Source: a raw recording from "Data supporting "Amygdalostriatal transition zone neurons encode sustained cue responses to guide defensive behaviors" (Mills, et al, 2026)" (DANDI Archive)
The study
The authors record neurons of the amygdalostriatal transition zone (ASt), between the amygdala and the tail of the striatum, in freely moving mice to ask how they represent reward and threat cues and how this relates to defensive behaviour.

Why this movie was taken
It is one of many recordings, covering Drd1a or Drd2 neurons, paired or unpaired tones, and contextual fear conditioning. Here a male Drd2-Cre mouse (J642), trained on a reward tone and a shock tone, gets one shock-tone trial (imaged trial 7 of 30). A one-photon head-mounted Miniscope images a calcium indicator (unnamed) that brightens with activity. Left: fluorescence, mostly out-of-focus glow. Right: local change from each pixel's baseline (30th percentile of the clip), smoothed, with diffuse background subtracted; bright spots can be active cells, paired light and dark edges are residual motion. Clip 0 to 21.06 s, 159 frames, about 0.13 s apart, 2 raw frames averaged each. Tone starts at 8.8 s, nominally 10 s long; shock delivery is not logged. Mouse in reward port 0.0–0.2 and 7.8–17.6 s. Motion-corrected by the authors; no scale; the change panel's range is narrow (-0.2 to +1.6 raw units); broad changes are suppressed there.

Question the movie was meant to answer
Does activity of Drd2-expressing ASt neurons change around a shock-predicting tone and, if so, when and where?

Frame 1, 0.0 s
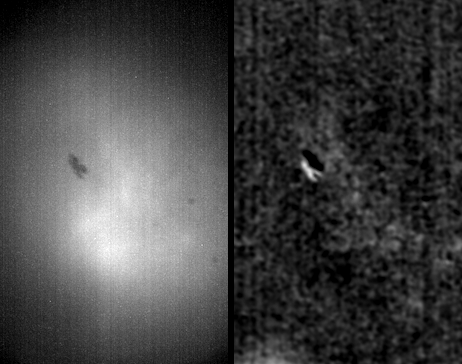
The cells being filmed are Drd2-expressing neurons of the amygdalostriatal transition zone, most of them probably medium spiny projection neurons like those of the neighbouring striatum. In striatum such cells are GABAergic, rest at a hyperpolarized potential, and fire when enough glutamatergic input arrives together; in the ASt, amygdala, cortex and thalamus could supply sound and threat information. Their D2 receptors are Gi-coupled, so dopamine tends to lower their excitability. Spiking opens voltage-gated calcium channels, and the indicator reports the calcium entry with a lag and a slower decay, so brightening stands for recent firing rather than single spikes. The trial asks whether a tone that has come to predict shock recruits these neurons, and whether any response follows the tone, the shock or the animal's own actions.

The tone is still 8.8 s away and the mouse is just leaving the reward port, so this is a pre-cue state. The population shows no clearly active cell: only faint, soft patches sit above baseline in and beside the brightest tissue, weak enough to be low ongoing activity or noise. The strong light-dark pair follows the edge of an opaque spot, so it reports tissue displacement, not firing. The large glow pools indicator light from many out-of-focus cells and processes, and does not by itself indicate high activity.

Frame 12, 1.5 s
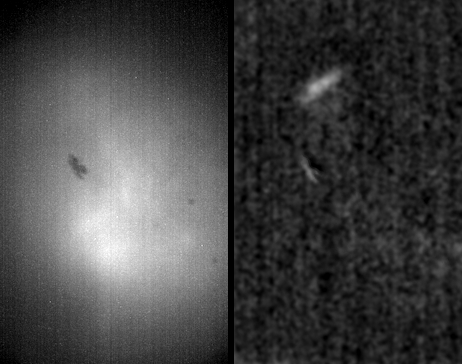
Individual Drd2 neurons are firing sparsely and at different times, well before the tone. One probable cell, toward the edge of the field below and beside the brightest tissue, brightens within the first 0.3 s and then dims until it is lost by 1.5 s. That fast rise and slower fall fits a brief burst of spikes followed by calcium clearance and indicator unbinding. As it fades, a second source across the field is faintly visible at 1.2 s and clear by 1.5 s. It has no dark partner, so calcium entry is likelier than displacement; its elongated shape could be one cell stretched by off-axis optics, or overlapping neighbours.

The light-dark pair at the opaque spot shrinks, so the tissue is settling toward its reference position, perhaps as the mouse moves away from the port. Leaving the port could drive these cells, but spontaneous firing is equally possible. Such pre-tone events set the background against which any tone response must be judged.

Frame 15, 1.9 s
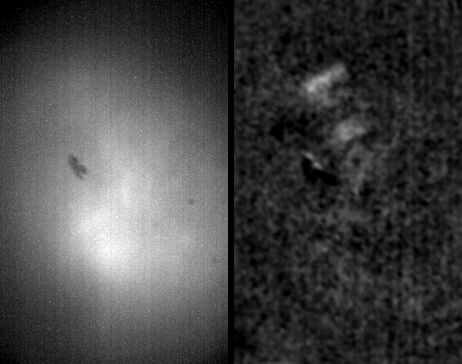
A second Drd2 neuron, or a small overlapping group, probably joins the one already active, so pre-tone firing briefly overlaps in neighbouring tissue. The earlier elongated source stays bright through 1.9 s, which suggests continued spiking or slow calcium clearance. Between it and the opaque spot, a new rounded patch is barely detectable at 1.6 s, distinct by 1.7 s and brighter at 1.9 s, a build-up that fits calcium entering over several spikes. Shared excitatory input could recruit both, but chance overlap is just as possible.

The tissue is also moving again: the light-dark pair at the opaque spot nearly vanishes at 1.7 s, then returns reversed and larger at 1.9 s. The new patch grows with this shift, and a dark area develops nearby, so displacement may contribute; persistence once the tissue settles would favour firing. The mouse may be changing posture, which could both move the brain and engage these cells. With about 7 s until the tone, none of this is a tone response.

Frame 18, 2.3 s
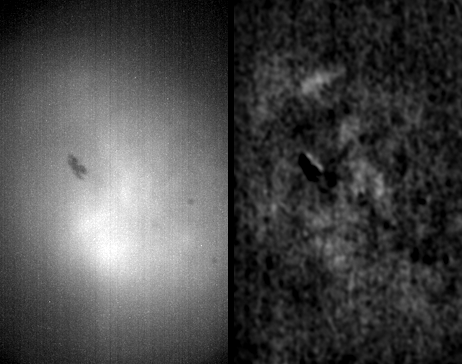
The two Drd2 sources active before the tone are now both declining, so their spiking has probably slowed or stopped while calcium is pumped out and the indicator unbinds. The elongated source dims but remains visible at 2.3 s. The rounded patch holds through 2.0 s, then shrinks and weakens, a shorter event than its neighbour's. It fades while the opaque spot's light-dark pair stays strong, so displacement along that one direction does not easily explain it, although a changing shift still could.

As these fade, a faint patch on the brighter-tissue side of the opaque spot gains a small brighter core by 2.3 s, possibly another neuron starting to fire. The glow of the whole field also rises by about 3% between 1.9 and 2.3 s, and the mottled brightening over the brightest tissue is its local trace. Low activity in many out-of-focus cells and processes could do this: indirect-pathway neurons of the nearby ventral tail striatum are more active when mice move than when they freeze (PMC9897731). A change of focus or blood volume would look similar, so it is not yet evidence of population recruitment.

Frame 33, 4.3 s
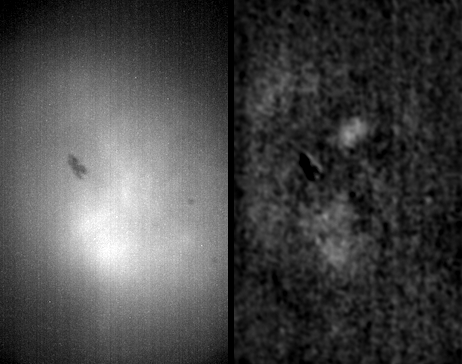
Two Drd2 sources fire in turn, roughly 6 and 5 s before the tone. The bright core on the brighter-tissue side of the opaque spot becomes a clear source, peaking at 2.4 to 2.5 s about as strongly as the elongated source had, and is gone by 2.9 s. Tissue displacement is then only a small fraction of its width, so a brief burst in one neuron is the likeliest cause.

The rounded source then probably fires again, more strongly than before. It is almost lost at 2.7 s, returns weakly by 2.9 to 3.2 s, jumps to a bright, slightly two-lobed peak at 3.9 to 4.0 s and falls well back by 4.3 s. The opaque spot's displacement is similar at 3.2 and 4.0 s, so a burst of spikes explains the jump better than movement. Two close neighbours firing together could give the two lobes.

The elongated source also recovers at 3.2 to 3.6 s and fades as its neighbour peaks, so the two are not locked together. The brightening over the brightest tissue persists with the raised glow of the whole field; low, diffuse activity or a sustained focus change both fit.

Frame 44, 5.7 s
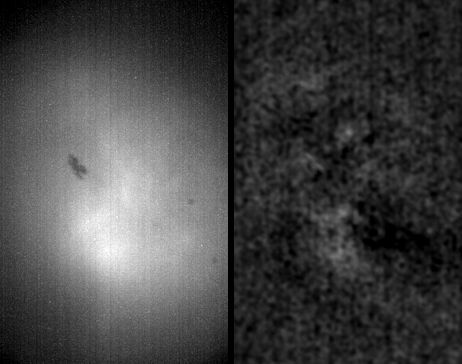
The rounded Drd2 source stops firing, and with no other discrete source clearly active, the population returns to a quiet pre-tone state. The source dims at 4.5 s and is lost by 4.8 s, as expected when spiking ends and calcium is cleared. A small, weak spot at the same place at 5.7 s may be the same cell starting to fire again, but one faint frame cannot establish that.

The diffuse brightening over the brightest tissue persists to 5.5 s while the opaque spot's displacement signal shrinks almost to nothing, so sideways displacement does not sustain it. Low activity in many cells and processes, or slow focus drift, remains possible.

At 5.7 s, a broad strip beside this tissue abruptly falls below its baseline. Calcium clearance would probably be slower and more gradual, so a change in focus or tissue position, perhaps as the mouse moves, is likelier than coordinated silencing. The tone is still about 3 s away.

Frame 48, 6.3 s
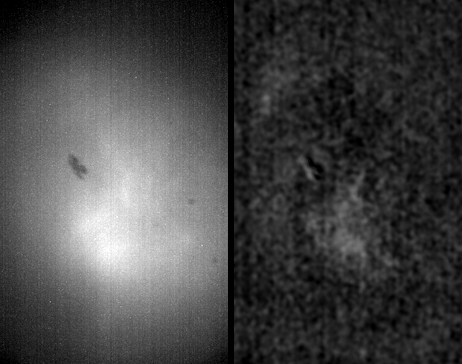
The Drd2 population stays largely quiet, about 2.5 s before the tone, and the apparent dimming at 5.7 s was probably not neuronal silencing. The strip below baseline persists at 5.9 s and is essentially gone by 6.0 s. Many cells would have to lose and regain calcium together within about 0.3 s, so a brief tissue or focus shift is likelier. The weak spot at the rounded source's site fades over the same frames and is lost by about 6.1 s. It therefore gives no good evidence that the cell resumed firing, and may have been part of that shift.

The diffuse brightening over the brightest tissue outlasts this disturbance and stays while the opaque spot's light-dark pair grows again. Low activity in many cells and processes, or slow focus drift, still fits. Far from it, toward the field's edge beyond the opaque spot, a faint small patch appears by 6.3 s, possibly another neuron beginning to fire but not yet confirmed.

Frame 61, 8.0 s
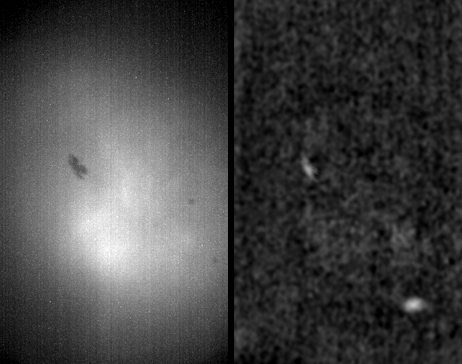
One Drd2 neuron fires a clear burst as the mouse arrives at the reward port, still before the tone. It is silent at 7.2 s, faint at 7.3 s, brightest at 7.6 to 7.7 s and already dimmer by 8.0 s. This compact source has no dark partner and keeps its place while the opaque spot's displacement changes, so calcium entry then clearance fits well. It lies at the same site as the cell that brightened and decayed at the start, when the mouse was leaving the port, so one cell has now been active around two port visits. Its rise precedes port entry at 7.8 s and falls at the end of a fast run, so approach, reward expectation or stopping could drive it; two events cannot exclude chance.

During that run, at 6.9 s, the site of the elongated source and a small site across the field brighten weakly for about 0.3 s, as a few spikes or a movement jolt would do. The broad glow at the lower edge at 7.2 s fades within about 0.5 s and is probably movement. The brightening over the brightest tissue declines gradually from 7.2 s and is about half gone by 8.0 s, along with the whole field's glow, as the mouse slows. Reduced background activity at rest or a posture-linked focus change would both fit.

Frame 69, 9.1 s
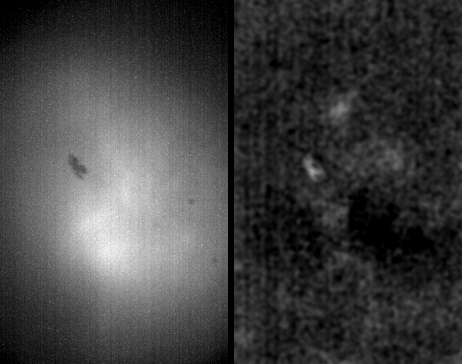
Within about 0.3 s of tone onset the whole field's fluorescence drops by about 3%, and only one candidate Drd2 source brightens, so there is no clear recruitment. The drop appears between 8.8 and 9.1 s and is deepest in the broad dark area that opens beside the brightest tissue. A sudden loss of background activity would have to spread almost everywhere within about 0.3 s, and a similar, briefer drop came at 5.7 s with no tone, so a tissue or focus shift is likelier, perhaps a small startle to the sound. The mouse is in the port and has slowed to about 20 camera pixels per second, so this is not locomotion. A separate, smaller dark patch near the opaque spot had formed by 8.4 s and cannot be due to the tone.

The cell that fired around port entry fades steadily through 8.4 s and is almost lost by 8.7 s, so the tone did not end its burst.

Beyond the opaque spot, a soft patch appears faintly at 8.9 s and is clearer at 9.1 s. That latency suits fast auditory input reaching one or a few neurons, but it grows with the field-wide drop, so movement could produce it. A broader patch beside the opaque spot strengthens in the same frames; a fainter, nearer patch at 8.5 s may have been its start.

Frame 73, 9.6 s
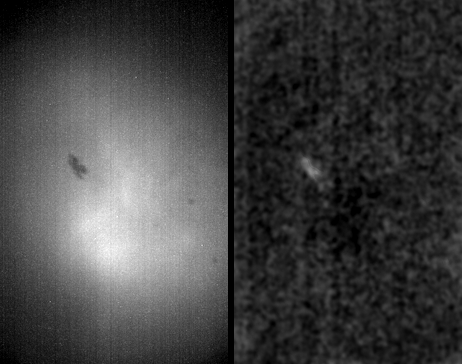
By about 0.8 s into the tone, no discrete Drd2 source is active, and the one candidate early response has not lasted. The soft patch beyond the opaque spot holds at 9.2 s, is barely visible at 9.3 s and is lost by 9.5 s. Indicator decay could be that fast after a very weak response, so the loss alone does not decide it. However, the broader patch and most of the large dark area fade over the same frames. Brightening and dimming that reverse together across separate tissue fit a brief focus or tissue shift better than some cells firing while others are silenced, so the candidate was more likely movement than an auditory response.

The whole field's glow recovers only part of its fall and stays about 1.5% below its pre-tone level. That could be a held change in posture or focus, or less background activity in out-of-focus cells while the mouse stays still. The persistent bright signal on the opaque spot fits this: the spot blocks part of the glow, so it darkens less than its surroundings when the field dims, and its position has shifted little. Later or out-of-focus responses remain possible.

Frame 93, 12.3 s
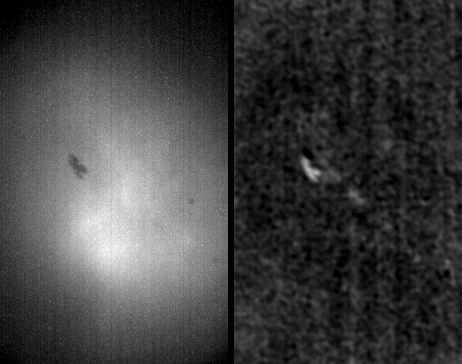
One Drd2 neuron, or a few overlapping neighbours, probably fires a burst during the tone, the clearest discrete activity since tone onset. The source lies toward the brighter tissue from the opaque spot. It is faint at 10.0 s, bright from 10.5 to 11.0 s, weaker at 11.3 s and reduced to a thin trace by 11.9 s, which fits calcium entry over several spikes followed by clearance. The tissue hardly moves and the field's glow is flat while it rises and falls, so movement is a poor explanation. Its irregular outline could come from overlapping cells or nearby processes.

The rise begins about 1.1 s into the tone, late for a fast sensory response, so threat evaluation could drive it. The mouse stays in the port and almost still, so locomotion could not. Bursts also occurred before the tone, so chance remains possible.

At 12.0 s the whole field dims by nearly 2% for a single frame, in almost the same pattern as at tone onset, and then recovers. Calcium could not fall and return within about 0.3 s, so this is mechanical, which makes a tissue shift the likelier cause of the onset drop too. The faint return of the source at 12.3 s does not establish renewed firing, and recruitment stays local.

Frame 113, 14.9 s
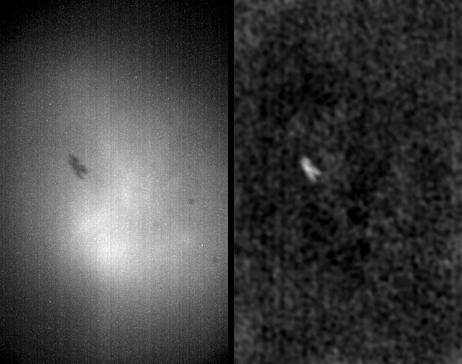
The Drd2 population falls quiet in the middle of the tone, so the burst that began about 1.1 s after tone onset does not develop into sustained or spreading activity. The weak source at 12.3 s is faint at 12.7 s and absent from 13.2 s, so that return was at most a few spikes. A soft patch on the far side of the opaque spot from the brightest tissue shows at 12.5 to 12.8 s and is gone by 13.2 s. It sits close to the patch seen just after tone onset and appears without any field-wide drop, so a weak, out-of-focus cell there is now somewhat more plausible, though unconfirmed.

From 13.2 to 14.9 s no discrete cell is active, although the mouse stays in the port and the tone is nominally still on. The mouse is almost motionless, at about 6 to 20 camera pixels per second against 70 to 700 before it reached the port, and tissue displacement is minimal. Whether it is freezing or waiting for reward cannot be told. The field's glow stays at its lowest sustained level, as expected if background activity or focus depends on movement state.

A weak, patchy darkening gathers over and beside the silent source by 14.5 s. Reduced firing or slow focus drift could each explain it.

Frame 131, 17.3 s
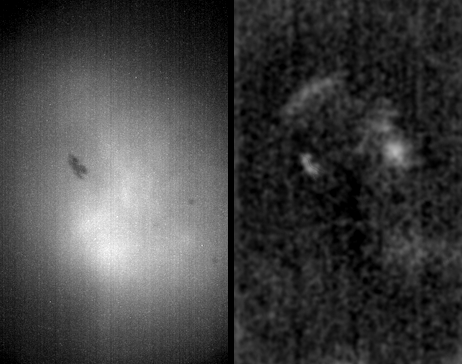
Drd2 neurons become active again late in the tone, at several sites in turn rather than together. A small source on the brighter-tissue side of the opaque spot appears at 15.3 s, peaks near 15.7 s and is almost gone by 16.5 s, while tissue and glow stay steady. It lies at the same site as the burst early in the tone, so the same neuron, or the same tight group, has probably fired twice while the mouse sits still in the port.

As it fades, a broad glow beside the brightest tissue appears at 16.5 s, lasts about a second and is weakening by 17.3 s, probably one or more out-of-focus cells.

By 17.3 s a stronger, rounded source has appeared across the field from the opaque spot, with a softer patch beside it, suggesting one neuron and perhaps a neighbour. A faint arc forms in the same frame near the site of the elongated source active before the tone, so that source may also be starting to fire. Displacement is negligible and the field's glow is flat, so movement is a weak explanation for either. The mouse leaves the port about 0.3 s later, so preparing to withdraw could drive this as plausibly as shock anticipation.

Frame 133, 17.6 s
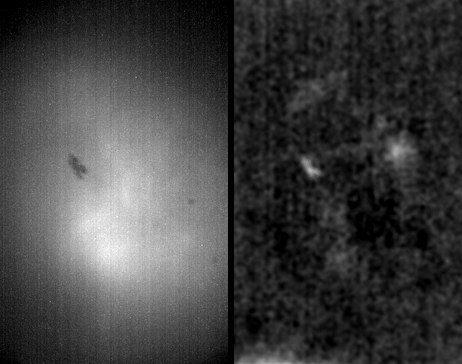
The rounded Drd2 source reports firing that began before the mouse withdrew from the port. It outlives its first frame, brightens in the same place to a peak at 17.5 s and is clearly dimmer by 17.6 s, while the tissue stays in place and the field's glow is flat. Calcium entry over a few spikes, then clearance, fits; the loss of about a quarter of its signal in one frame matches the pace at which the port-entry cell faded. The softer patch beside it fades too, leaving a second neuron unconfirmed.

As the mouse leaves at 17.6 s, the arc weakens, the dark area broadens and a glow appears abruptly at the field's lower edge. A similar edge glow came during the run just before port entry, so it more likely reflects head or body movement than cells recruited together. The tone should still be on, so withdrawal and shock anticipation remain inseparable.

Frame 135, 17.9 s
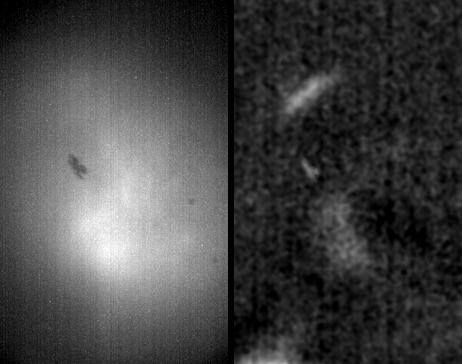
The rounded Drd2 source goes quiet as the mouse pulls away from the port: it is weak by 17.7 s and essentially lost by 17.9 s, about 0.4 s after its peak. This decay has nearly the same time constant as that of the cell active around port entry, about a third of a second, so clearance after a short burst is enough to explain it. Most of the loss also comes before the field's glow changes.

The elongated source beyond the opaque spot, near the earlier arc, meanwhile brightens over two frames and is visible in the raw fluorescence. It occupies nearly the same site as the elongated source active before the tone, and the tissue barely moves, so a neuron firing as the mouse withdraws is likely.

The whole field's glow steps up by nearly 3% by 17.9 s, with diffuse brightening over the brightest tissue, undoing the fall that came around port entry and tone onset. It therefore follows the mouse's movement or posture rather than the tone, which is still nominally on. Movement-linked activity of many out-of-focus cells could contribute, as could a focus change; the lower-edge glow persists.

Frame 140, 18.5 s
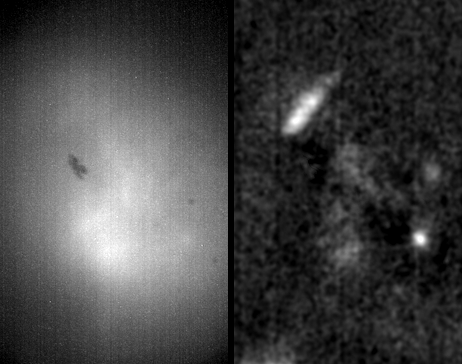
Several Drd2 sites brighten together about 9.7 s into the tone, the most synchronous change so far, and probably report real firing. A compact source across the field from the opaque spot is barely detectable at 18.4 s and bright at 18.5 s, with a fainter patch near it. The elongated source beyond the opaque spot, which had been fading since 18.0 s, surges from 18.4 s. It is the end nearest the opaque spot that surges, a part that stayed dark whenever the elongated source was active before, so a second, neighbouring neuron has very probably joined. A soft patch on the brighter-tissue side of the spot also begins to brighten.

Shared excitatory input could align the cells. The tissue is almost motionless and the field's glow is steady, so a shift does not explain the rise. The dark areas in the same frame may partly be a by-product of background subtraction.

The mouse left the port about 0.9 s earlier and is now running, at a mean of 277 camera pixels per second. Yet its fastest run, before the tone, activated neither the compact cell nor this new end, so running alone is a weak explanation. The tone should end near 18.8 s, so an unlogged shock, late anticipation or a specific escape action could each be the trigger.

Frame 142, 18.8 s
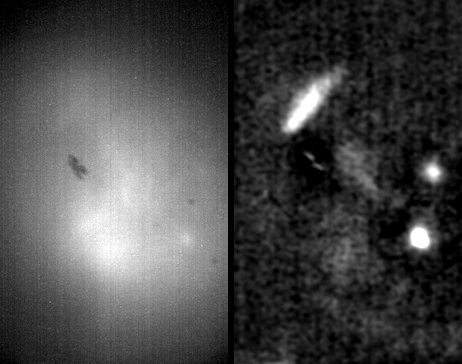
Three Drd2 sites are now firing strongly together as the tone nominally ends, and their persistence strengthens the case for real spiking. The compact source strengthens by 18.7 s and stays bright at 18.8 s, enough to stand out in the raw fluorescence. Its fainter neighbour climbs over both frames into a second distinct cell, while the elongated source brightens and then holds. At the elongated site the end nearest the opaque spot peaks first, at 18.7 s, and the far end is still climbing, as expected of two overlapping cells. All keep their places, and displacement is a small fraction of their width, so continued calcium entry during bursts fits best. A softer patch on the brighter-tissue side of the opaque spot brightens too, probably an out-of-focus source.

The staggered rises could reflect different spike rates or input strengths under a shared excitatory drive. The whole field's glow also rises by about 2%, but only at 18.8 s, after the cells have started, so it did not create them. Because the rise began about 9.7 s after tone onset, an auditory onset response is unlikely; an unlogged shock, late anticipation or escape-related movement all remain possible. In the nearby ventral tail striatum, about 40% of indirect-pathway neurons respond to footshock and only about 8% to tones (PMC9897731), which makes shock a natural candidate.

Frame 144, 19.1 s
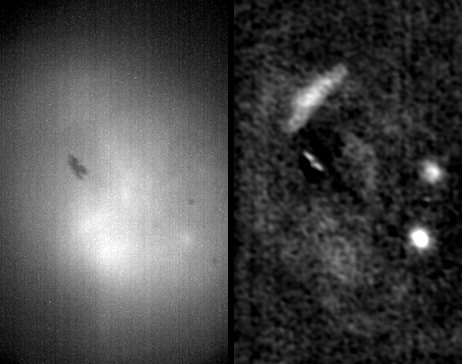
The Drd2 sources recruited late in the tone have passed their peaks, which fell between about 18.7 and 18.9 s, so their spiking has probably slowed or stopped while calcium is cleared. The compact cell still exceeds the display range, but its raw fluorescence has lost over 40% of its rise by 19.1 s, while its neighbour has lost about a fifth. This decay, slower than the rise, supports the case for real bursts.

At the elongated site the end nearest the opaque spot loses about three quarters of its signal, while the far end peaks later and has barely declined. Its brightest part therefore moves back away from the spot. Two ends with different peaks and decays are best explained by two overlapping cells, the nearer with the briefer burst. The spot's displacement grows slightly at the same time but is far too small to cause this.

No new discrete cell joins, so the tone's end evokes no visible second wave. Calcium lags spiking, so the drive probably peaked before 18.8 s. A brief shock near the end of the tone would fit, as would anticipation or the escape run, which continues.

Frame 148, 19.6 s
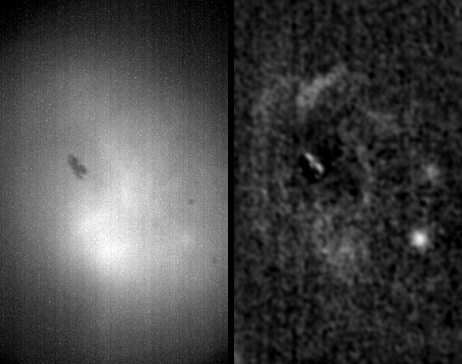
The Drd2 sources recruited late in the tone have stopped or nearly stopped firing, and their calcium is being cleared with no sign of a second burst. Each dims stepwise in place from 19.1 to 19.6 s: the compact cell drops back within the display range but remains clear, while its neighbour and the elongated source are only faint. By 19.6 s the compact cell keeps about a quarter of its peak rise and its neighbour a little under half. Displacement stays well below the width of the cells, so movement explains this poorly.

The compact cell outlasts the others because it started higher: its signal falls proportionally faster than its neighbour's, so extra spikes are not needed. At the elongated site the end nearest the spot is lost first, again as expected of two overlapping cells.

No other discrete cell joins after the tone's nominal end, and the cells fade while the mouse is still running, at a mean of about 250 camera pixels per second. The drive was therefore transient and did not simply track running. That fits a brief shock, but equally a specific escape action or late anticipation.

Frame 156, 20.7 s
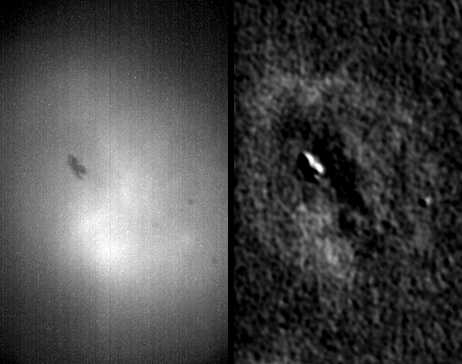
The Drd2 population returns to a quiet state, with the late-tone response over by about 1.5 s after the tone's nominal end. The compact cell keeps fading in place, dimmer at 19.7 s, faint at 20.0 s and essentially lost by 20.5 s, about 2 s after it rose. Its neighbour and the elongated source are gone as discrete sources by 20.0 s. Calcium clearance without further spiking fits, and the earlier fading began while the tissue was steadier.

Tissue movement probably hastens the last part. Between 19.7 and 20.0 s the opaque spot's light-dark signal strengthens, a dark band deepens beside it, and a second, smaller opaque spot develops a pair offset in the same direction. The band is therefore more likely displacement or refocusing than silenced neurons, and the small bright dot at 20.7 s is not a new cell.

The recruitment was thus selective and transient. Without a shock log, shock, anticipation and escape movement cannot be separated from this single trial.

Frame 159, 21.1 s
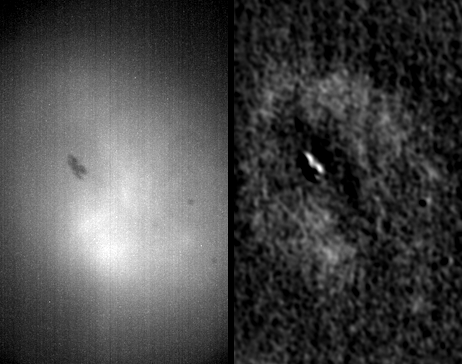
The Drd2 population stays quiet for the last 0.4 s, and none of the neurons recruited late in the tone clearly fires again, so that response ends as a single transient rather than leading into sustained activity. The only candidate source is a soft, weak patch near the field's edge, well below and beside the brightest tissue. It is hinted at by 20.8 s, persists to 21.1 s and lies almost exactly where the cell active around the first two port visits lies, so a few spikes in that cell are possible but unconfirmed.

The dark band beside the opaque spot narrows and partly refills while diffuse brightening spreads through tissue beyond it. The spot's own signal changes little, but the pair at the smaller opaque spot weakens and one appears at a third. Displacement is now the largest of the clip, so the tissue is probably still shifting or refocusing, which explains these broad changes better than population firing.

In this trial, the clearest activity was local and late, about 9.7 s after tone onset. Because separate bursts preceded the tone, one trial cannot establish cue tuning.

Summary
Drd2-expressing ASt neurons, probably mostly GABAergic projection neurons, stay largely silent until converging excitatory input makes them spike. Calcium then enters, and the indicator brightens quickly and fades over about a second.

Before the tone, individual sources fired sparsely: a compact one fading from the start and firing again around port entry (7.3 to 8.5 s), an elongated one (about 1.2 to 3.6 s), a brief one at 2.4 s and a rounded one (peak 4.0 s). Tone onset at 8.8 s recruited no clear cell; a soft patch at 8.9 to 9.2 s was more likely movement, though a weak patch returned close by at 12.7 s. One site probably fired twice while the mouse sat nearly still in the port (10.0 to 11.9 s, then near 15.7 s), with quiet between. A rounded source fired just before port exit (17.3 to 17.9 s), and the elongated one as the mouse withdrew.

The strongest event began at 18.5 s, when three separate sites brightened together as the mouse ran from the port. They peaked between 18.7 and 18.9 s, as the tone nominally ended, then faded in place by about 20.5 s. The whole field's glow was higher while the mouse moved and fell by about 3% around tone onset; abrupt steps in it mostly fit tissue or focus shifts, but movement-linked background activity cannot be excluded.

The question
Partly. Activity did change: three discrete sites, two cell-like and one elongated, rose about 9.7 s after tone onset and outshone other discrete activity. The frames from 18.5 to 19.6 s show this best. They lay on both sides of the opaque spot, with a softer patch between them, while the brightest tissue showed no discrete cell.

The tone's onset gave no convincing cellular response. The field-wide drop at 8.8 to 9.1 s recurred at 12.0 s in almost the same pattern for a single frame, too brief for calcium, so it was probably mechanical. The weaker burst from 10.0 to 11.9 s may be chance, since similar bursts preceded the tone. The late timing fits an unlogged shock, late anticipation or an escape action. Running alone is unlikely to explain it, because the faster run before port entry activated neither the compact cell nor the near end of the elongated site. In the nearby ventral tail striatum, indirect-pathway neurons respond to footshock and movement onset more often than to tones (PMC9897731). One trial cannot choose between these causes, establish cue tuning, or show that the response is typical of Drd2 neurons.

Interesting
1. One site was active around two port visits: as the mouse left at the start, and from 7.3 s, before port entry at 7.8 s. It may encode approach, reward expectation or the port itself. The firing is likely real; the link is uncertain, since it stayed almost silent at the exit at 17.6 s. Aligning this cell to many port entries and exits, with and without tones, and to movement would test it.

2. Three separated sites rose within about 0.3 s at 18.5 to 18.8 s while most other tissue showed no discrete source. They may form an ensemble sharing excitatory input. I am confident of the co-activation, but not of its cause. Cell extraction across all 30 trials, aligned to shock times and compared with shock-omission trials and matched runs, would show whether it recurs.

3. The elongated site probably holds two neighbouring neurons. Its far end was active before the tone, at withdrawal and late in the tone; the end nearest the opaque spot brightened only in the late event, peaking earlier and fading faster. Adjacent Drd2 neurons could therefore differ in what drives them. Confidence is moderate. Source separation or two-photon imaging would resolve the cells, and their tuning could then be compared.

